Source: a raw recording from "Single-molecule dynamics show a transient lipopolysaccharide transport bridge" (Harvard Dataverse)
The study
The authors label single subunits (LptA, B, C, D or E) of the machine that carries lipopolysaccharide (LPS) from the inner to the outer membrane and film them in bacteria, inferred to be live Escherichia coli, by single-molecule TIRF microscopy, which lights only the side of each cell next to the coverslip.

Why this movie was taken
It is one of several recordings of labelled LptB made with or without an inhibitor of LPS synthesis (LpxC); the slower frame rates in the collection were used for spot lifetimes. Grey is LptB, the cytoplasmic ATPase of the inner-membrane complex; tag and dye are unknown. Subunit and treatment (compound, dose and duration unknown) are inferred from file names. Nothing is added during filming. 150 frames, 0.50 s apart, 0 to 74.8 s, are the start of a 200 s recording. The view is a spot-rich 30.7 µm crop at 0.080 µm per pixel, lightly smoothed, background-subtracted, with fixed contrast; the brightest objects saturate. Bleaching and drift are uncorrected, and cell outlines are not shown. Spots may vanish by bleaching, blinking or leaving the lit zone; some may be dye on the glass. Brightness and spot counts cannot be compared between movies.

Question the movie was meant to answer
How long do individual LptB spots stay in place and visible when LPS synthesis is inhibited, compared with untreated cells?

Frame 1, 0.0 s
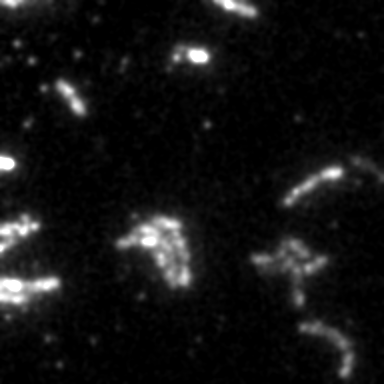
Each bright rod or curved filament is probably one or a few *E. coli* cells whose coverslip-facing envelope carries many labelled LptB molecules. From other work, an LptB dimer sits on the cytoplasmic face of the inner membrane with LptF, LptG and LptC. It hydrolyses ATP to push LPS up a periplasmic bridge of LptA to LptD/E in the outer membrane. A complex joined to that bridge should be held nearly still, whereas an unbridged one can diffuse in the inner membrane. Blocking LpxC, the first committed step of lipid A synthesis, starves the machine of cargo. The experiment asks whether LptB then stays in place for a shorter or longer time. The file name suggests these cells were already treated, so the response to the drug's arrival is not being filmed.

At the start, LptB is plentiful: spots overlap into beaded bands along cells roughly 3 to 6 µm long, singly and in clumps. The beading suggests locally concentrated or slow-moving LptB, but one frame cannot show mobility. Label differs strongly between cells, and the saturated patches probably hold many molecules, perhaps aggregates. Isolated faint spots away from the cells may be dye on glass. Individual lifetimes will become readable only as the label thins.

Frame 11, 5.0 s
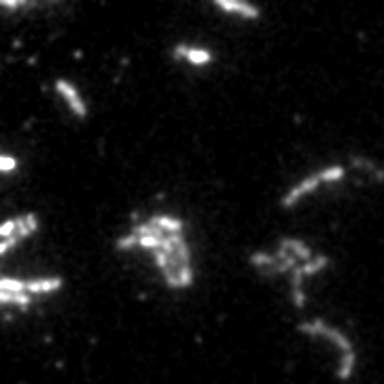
Some of the LptB pool is rearranging along the envelope within a second or so, while other LptB stays put. In the paired cells at the left edge, the outer beads near the cell end regroup almost every sampled frame while the cells themselves stay still, probably as inner-membrane complexes diffuse without a bridge holding them. Blinking and chance overlap of neighbouring molecules could produce the same shuffling. One bright bead about a micrometre behind the tip, however, holds its place through nearly all of these 5 s. So the beads include both mobile label and at least one local concentration, although that bead could keep its place while its molecules are replaced.

In the cell below them, a row of beads resolves by 3.5 s and keeps much the same spacing to 5.0 s, so some LptB may be held for at least 1.5 s. The saturated bodies do not move, as expected of aggregates, though saturation would hide internal exchange.

Most label survives 5 s. Two isolated spots drop abruptly, one to nothing and one to about half, while several others persist in place. Sudden single drops fit the bleaching of one dye at a time on the glass. Crowding still prevents reading LptB lifetimes or any inhibitor effect.

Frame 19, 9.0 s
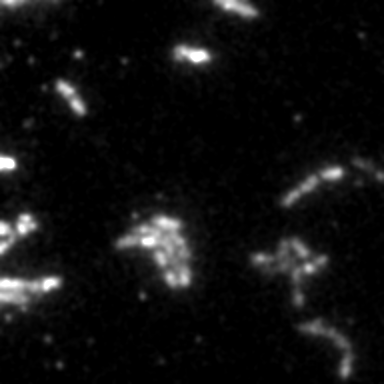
LptB keeps redistributing inside cells that themselves hold still, so part of the pool is probably mobile in the inner membrane. Near the end of the paired cells at the left edge, bars of LptB merge within 0.5 s, then regroup repeatedly into a compact cluster at 9.0 s. The bead about a micrometre behind the tip is still found in the same place in most of these frames, so the regrouping happens around a site that LptB keeps occupying.

The cell below limits my suggestion that its row of beads might be held. The two beads nearest the end merge between 5.5 and 6.5 s into one brighter patch, while the third stays distinct behind it until about 8.5 s and has dimmed by 9.0 s. Any holding there lasted only seconds, or different molecules passed through similar positions.

The short isolated rod again shows a dim gap near its middle, where one was already visible at 0 s. A dip that returns to mid-cell could mark a constriction or the junction of two cells, with LptB fluctuating on either side of it; this label alone cannot tell.

Local brightening, as in the dim lobe beside the saturated body at the top, cannot come from bleaching; arriving molecules or blinking could explain it. The brightest body in the central clump stays put, fitting an aggregate or a stable cluster. Without an untreated comparison, none of this mobility can be assigned to LpxC inhibition.

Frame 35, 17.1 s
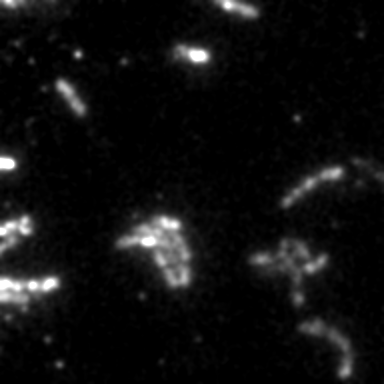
LptB continues to redistribute in cells that stay in place, with no sign of the pool as a whole becoming held or freed. Near the end of the paired cells at the left edge, the compact cluster loosens by 10.5 s, resolves into separate beads, and is a close pair at 17.1 s. Diffusion of unbridged complexes remains plausible, but blinking of crowded molecules could contribute. One of those beads stays at the familiar place behind the tip in nearly every frame, though it dims around 14 s, so that site keeps LptB even as its neighbours come and go.

The cell below shows a different mix: LptB stays concentrated near its end throughout these 8 s, although that patch changes shape, while the dim stretch behind it gains a distinct bead by 17.1 s. A lasting patch need not mean long-held molecules, since LptB could exchange within it. The short rod's middle fills in at about 14.6 s and is dim again in the same place by 17.1 s. LptB or its brightness therefore fluctuates there, but the repeated dip keeps a constriction or cell junction possible.

The central bright body and several isolated spots persist in place, the latter still consistent with dye on glass. Most label survives, so individual LptB lifetimes, and any effect of LpxC inhibition, remain unreadable here.

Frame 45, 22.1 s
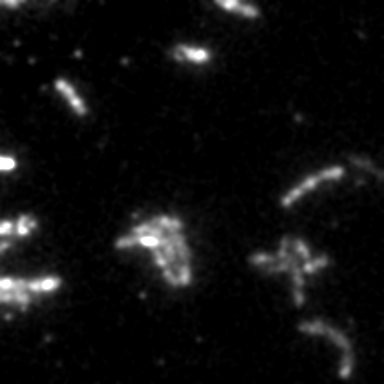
LptB keeps rearranging within stationary cells, while its patch near the end of the lower left-edge cell stays in place for another 5 s. Behind that patch, the bead seen at 17.1 s becomes two by 18.1 s, blurs at 18.6 s, re-forms and lies against the patch at 22.1 s. This fits mobile complexes beside a lasting concentration, but neither one molecule's path nor exchange within the patch can be followed.

In the paired cells above, the close pair dims by 18.6 s; LptB is then brightest along one edge from 19.6 to 21.1 s, and elsewhere by 22.1 s. Such a brief hold could be slowed diffusion, transient binding or chance overlap.

Two isolated spots lose signal without moving: one nearly vanishes, and another stays bright to 21.1 s and then drops. Bleaching or blinking of dye on glass explains this well, a warning that disappearance alone does not measure LptB release. No LpxC effect is separable yet.

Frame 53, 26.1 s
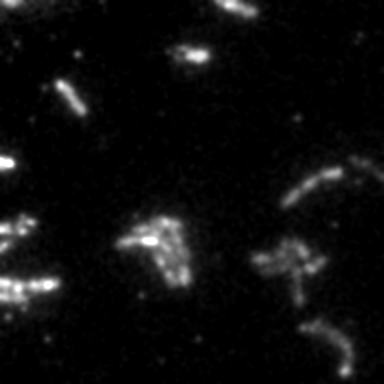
LptB still splits into lasting concentrations and a pool that reshuffles within a second, with no net shift between them. In the lower left-edge cell, the patch near the end has now kept its place for about 17 s, while the stretch behind it changes from a blurred band to separate beads, one especially distinct at 25.6 and 26.1 s. In the paired cells above, a bright cluster thins, regroups, briefly forms a ring of beads at 25.6 s and then opens into separate spots, probably through diffusion plus blinking. One bead of that group, behind the tip, keeps the same place in almost every frame, so even this restless cell has a spot that LptB favours.

The lower-right curved cell also keeps LptB brightest at one tip. Such tip signal could mean local retention, but membrane curving through the lit zone can stack more molecules into one spot, so it is not evidence of bridge binding.

Another isolated spot near the short rod vanishes in place after 24.6 s, and a second goes the same way about a second later, while their brighter neighbour persists. Each is lost in one abrupt drop, again fitting bleaching or blinking of dye on glass. LptB lifetimes remain unreadable in the crowded cells.

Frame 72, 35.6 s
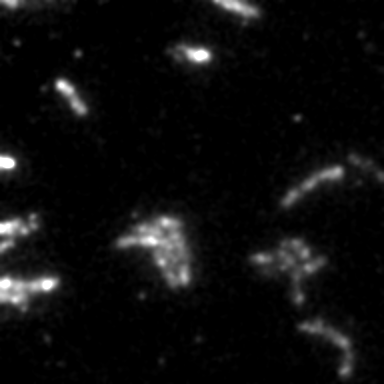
Two local LptB concentrations weaken while another holds, so bright patches in these cells do not share one lifetime. In the lower left-edge cell, the patch near the end has stayed in place for about 27 s, with only small fluctuations in brightness. In the lower-right curved cell, the tip signal persists to 31.1 s and then fades by 35.6 s. The central bright body also looks smaller and less saturated at the end, so my reading of it as a stable aggregate is less secure; bleaching or loss of molecules would both fit. The saturated body at the top behaves differently: it dims by about a fifth near 29 s and has brightened again by 35.6 s. Such a recovery cannot be bleaching and points to LptB moving or blinking within it.

In the paired left-edge cells, LptB still regroups between samples, gathering into two bright beads at 31.1 s and spreading again by 32.6 s. A bead at the usual place behind the tip remains through almost all of this, so the regrouping does not empty that site. The isolated spot below the lower left-edge cell vanishes in place near 31 s, like earlier glass-bound candidates. Crowded patches report the balance of many molecules, so no LptB lifetime or LpxC effect emerges.

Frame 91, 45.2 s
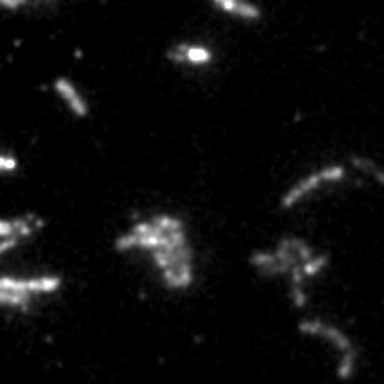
LptB gathers and disperses locally within seconds, while the lower left-edge cell still keeps a concentration near its end after about 36 s. In the paired cells above, the bead behind the tip swells into a saturated focus between 37.7 and 39.7 s, opens into a curved group by 40.2 s and has broken into scattered spots by 43.7 s. The surge lasted about 4 s, but a weaker bead was there before it and remains there afterwards. LptB was therefore probably gathering briefly at a place it already favoured rather than meeting by chance in open membrane, although blinking could exaggerate the surge.

The lasting patch in the lower cell spreads into a short bar and the stretch behind it fills in, consistent with redistribution along the membrane. The saturated body at the left edge narrows to a bright spot with a dimmer neck by 45.2 s, so it may not be the inert aggregate I suggested; partial bleaching could also reveal such structure.

An isolated spot above the right-hand curved cell fades in place, while another near the short rod persists. This again fits variable dye survival on glass, and no LpxC effect can be separated.

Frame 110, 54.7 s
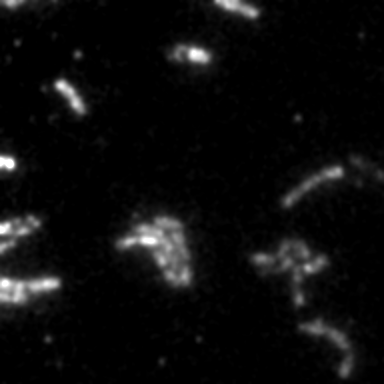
LptB's concentration near the end of the lower left-edge cell persists for about 46 s but keeps changing shape. It tightens into a compact oval at 46.7 to 48.2 s, then stretches along the cell into a dimmer, more even bar by 54.7 s. The return from bar to oval and back suggests LptB moves within a favoured region of membrane rather than sitting in a rigid cluster; blinking could add to the effect. In the paired cells above, beads still regroup around the one that keeps its place behind the tip, so a mobile pool and a lasting site coexist there.

The saturated body at the top shrinks and dims by 54.7 s, fitting bleaching or loss of molecules, whereas the bright bar in the central clump, visible since the start, holds its place.

The isolated spot near the short rod nearly doubles in brightness from about 46 to 50.7 s, then drops abruptly to its previous level. It was at the same higher level from about 9 to 21 s. Two repeatable levels suggest two dyes at one place, one of them blinking, rather than arrival and release of LptB. The spot I described as fading above the right-hand curved cell is still visible, slightly clearer. Another below the central clump vanishes after 50.2 s. No LpxC effect is separable.

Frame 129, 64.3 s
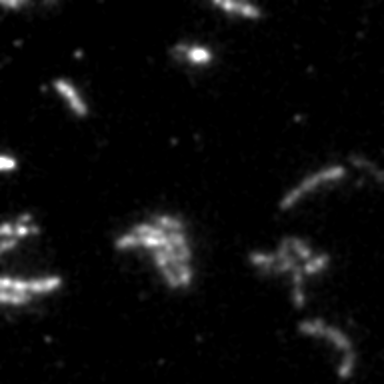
LptB is still exchanging or blinking inside its brightest accumulations. The two-part saturated body at the left edge fills in and splits repeatedly, and is continuous again at 64.3 s. The main spot of the top body regains brightness and rounds up while its dim lobe fades. Bleaching alone cannot explain these recoveries, so the top body's earlier dimming was not simply permanent loss of label.

In the lower left-edge cell, LptB near the end goes from an off-tip bead at 56.2 s to a dim, nearly even bar at about 58 s, then gathers at the tip by 61.2 s. By 64.3 s it stands out little from the beads behind it, which weakens my idea of a favoured membrane region. Complexes in the paired cells briefly form a ring-like group, then a bright focus. That focus lies where the one near 38 s formed, so LptB returns to the same site rather than gathering anywhere.

Several isolated spots stay in place throughout, but the one beside the central clump is lost abruptly at about 61.5 s. Above that clump a new spot appears at 62.2 s and stays to 64.3 s, near a much fainter one that flickers in place, probably as dye blinks on or lands on glass. No LpxC effect is separable.

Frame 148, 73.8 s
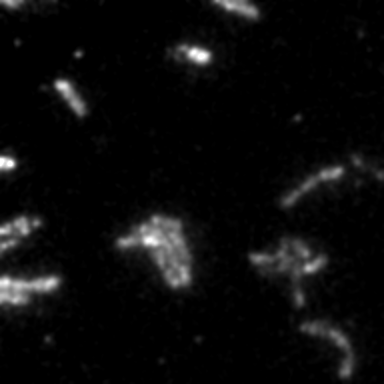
LptB gathers for a few seconds and then disperses. In the paired left-edge cells, the bright focus stretches at 65.8 s, is compact again at 67.3 s, opens into a bar by 69.3 s and has spread among weaker beads by 73.8 s. It lasted about 5 s, at the same site as the earlier focus, so some feature of this place, such as transient binding, slowed diffusion or closer contact with the glass, probably favours LptB there. A changing set of molecules or blinking could sustain it.

In the lower left-edge cell, LptB regathers just behind the tip at 67.3 s, then spreads toward it. This return partly restores my idea of a favoured region, though membrane lying closer to the coverslip could also favour signal there. The central clump keeps its bright focus throughout, marking a more durable accumulation without showing that individual molecules stay.

The spot that appeared above that clump does not just fade. At 64.8 s its signal is shared between two places, and from 65.3 to 68.8 s it sits about 1.9 µm away; it then jumps about 1.5 µm further by 69.8 s and is gone by 71.3 s. This looks like one labelled particle pausing and hopping outside the cells, probably free dye or released protein touching the glass. Its disappearance from each place is movement, not bleaching. Several other isolated spots persist. Crowding still hides single-LptB lifetimes, and LpxC inhibition cannot be judged without the untreated comparison.

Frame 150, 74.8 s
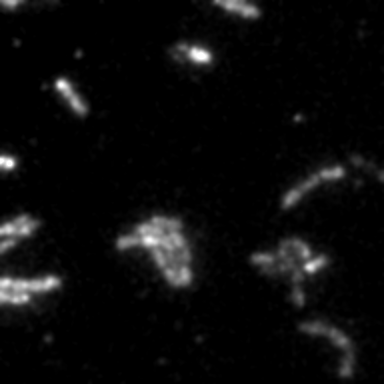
LptB still reshuffles between consecutive 0.5 s frames in this last second, with no net shift in the pool as a whole. In the paired left-edge cells, a separate bead at the tip stays through 74.3 s, then merges into a smoother band by 74.8 s, as mobile complexes or blinking molecules would do. The neighbouring cell below still has LptB brightest near its end, and the central clump's focus lengthens at 74.3 s and is compact again at 74.8 s, so the accumulation persists while its make-up or brightness fluctuates.

The isolated spot above the right-hand curved cell dims to about two thirds of its usual brightness at 74.3 s and recovers in place. It never goes dark and has fluctuated this much before, so this is ordinary flicker rather than an arrival or departure.

Over 75 s, the unsaturated cell areas have lost roughly a quarter of their signal, as slow bleaching would produce, though some loss of LptB from the lit membrane cannot be excluded. These cells probably combine mobile LptB with a few sites that stay occupied much longer, including one behind the tip in the paired cells, but neither is shown to be bridge-bound. Whether LpxC inhibition changes LptB's stay needs resolved single molecules, a bleaching correction and untreated cells.

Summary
From other work, LptB dimers power LPS transport: their ATP hydrolysis drives LPS from the inner membrane along an LptA bridge to LptD/E. Bridged complexes should be nearly still, and unbridged ones free to diffuse. Blocking LpxC in E. coli led to loss of LptA and LptD, taken as a sign that the bridge disassembles without LPS [PMC8727689]. Here LptB crowded the coverslip-facing envelope of probable *E. coli* cells, which stayed in place for 75 s while the label kept rearranging.

In the paired left-edge cells, beads regrouped within 0.5 to 1 s, probably by diffusion with blinking contributing. Yet one site about a micrometre behind the tip carried a bead in about 90% of frames, and both bright surges (about 38 to 42 s and 64 to 69 s) formed there. The neighbouring cell below kept LptB concentrated near its end from about 9 s to 55 s, but the patch changed shape, was nearly even at 58 s, regathered by 61.2 s, evened out again by 64.3 s and regathered at 67.3 s. The central clump's focus stayed throughout, mostly weaker after 35 s. Saturated bodies dimmed and partly recovered, so they were not simply inert aggregates. About a quarter of the unsaturated cell signal was lost by 75 s, probably mainly to bleaching, and the population showed no clear shift between held and mobile.

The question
This movie does not answer it. No single LptB molecule inside a cell can be followed from arrival to loss. It shows only how long groups of molecules hold together: from about a second to the full 75 s (central focus). Those times are not lifetimes, because molecules could exchange within a lasting patch. Isolated spots are easier to follow but may be dye on glass: many vanish in one abrupt step, one switches between two levels, and one hops about 1.9 µm and then 1.5 µm outside the cells, so disappearance from a place can be bleaching, blinking or movement.

Untreated movies of the same dataset give a limited comparison. There LptB shows more discrete spots that come and go: local slow fluctuations are about 26 to 29% of the mean in two untreated movies, against 6 to 8% in four treated ones, this movie included. In both groups those fluctuations fade at the same pace, with the correlation at 2 s down to about 35 to 40% of its value at 0.5 s, so no difference in residence time is shown. Fewer LptB spots held against a blurred mobile pool would fit the treated cells, but so would denser labelling, and bleaching is uncorrected. Treatment itself is only inferred from the file names.

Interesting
1. LptB favours particular places: the site behind the tip in the paired cells, the end of the lower left-edge cell, the upper end of the short rod (35.6 and 74.8 s) and one tip of the upper curved cell. This could mean retention or uneven contact with the glass. Confidence in the pattern is moderate to high, in retention low. Test: image a uniform inner-membrane marker alongside, and identify old and new poles.

2. Neighbouring cells differ strongly in LptB signal; the faint cell beside the upper curved one stays dim throughout. Expression, labelling or dye entry could differ, as could height above the glass. Confidence in the difference is high, in its cause low. Test: epifluorescence with a second, constitutive reporter.

3. Two bands are bent, the lower-right one sharply, and hold that shape for 75 s, and the short rod keeps returning to a dip in LptB near its middle. These could be curved or constricting cells, perhaps with stressed envelopes, or cells joined end to end. Confidence in any of these is low. Test: phase contrast with a membrane or septum stain, treated and untreated.

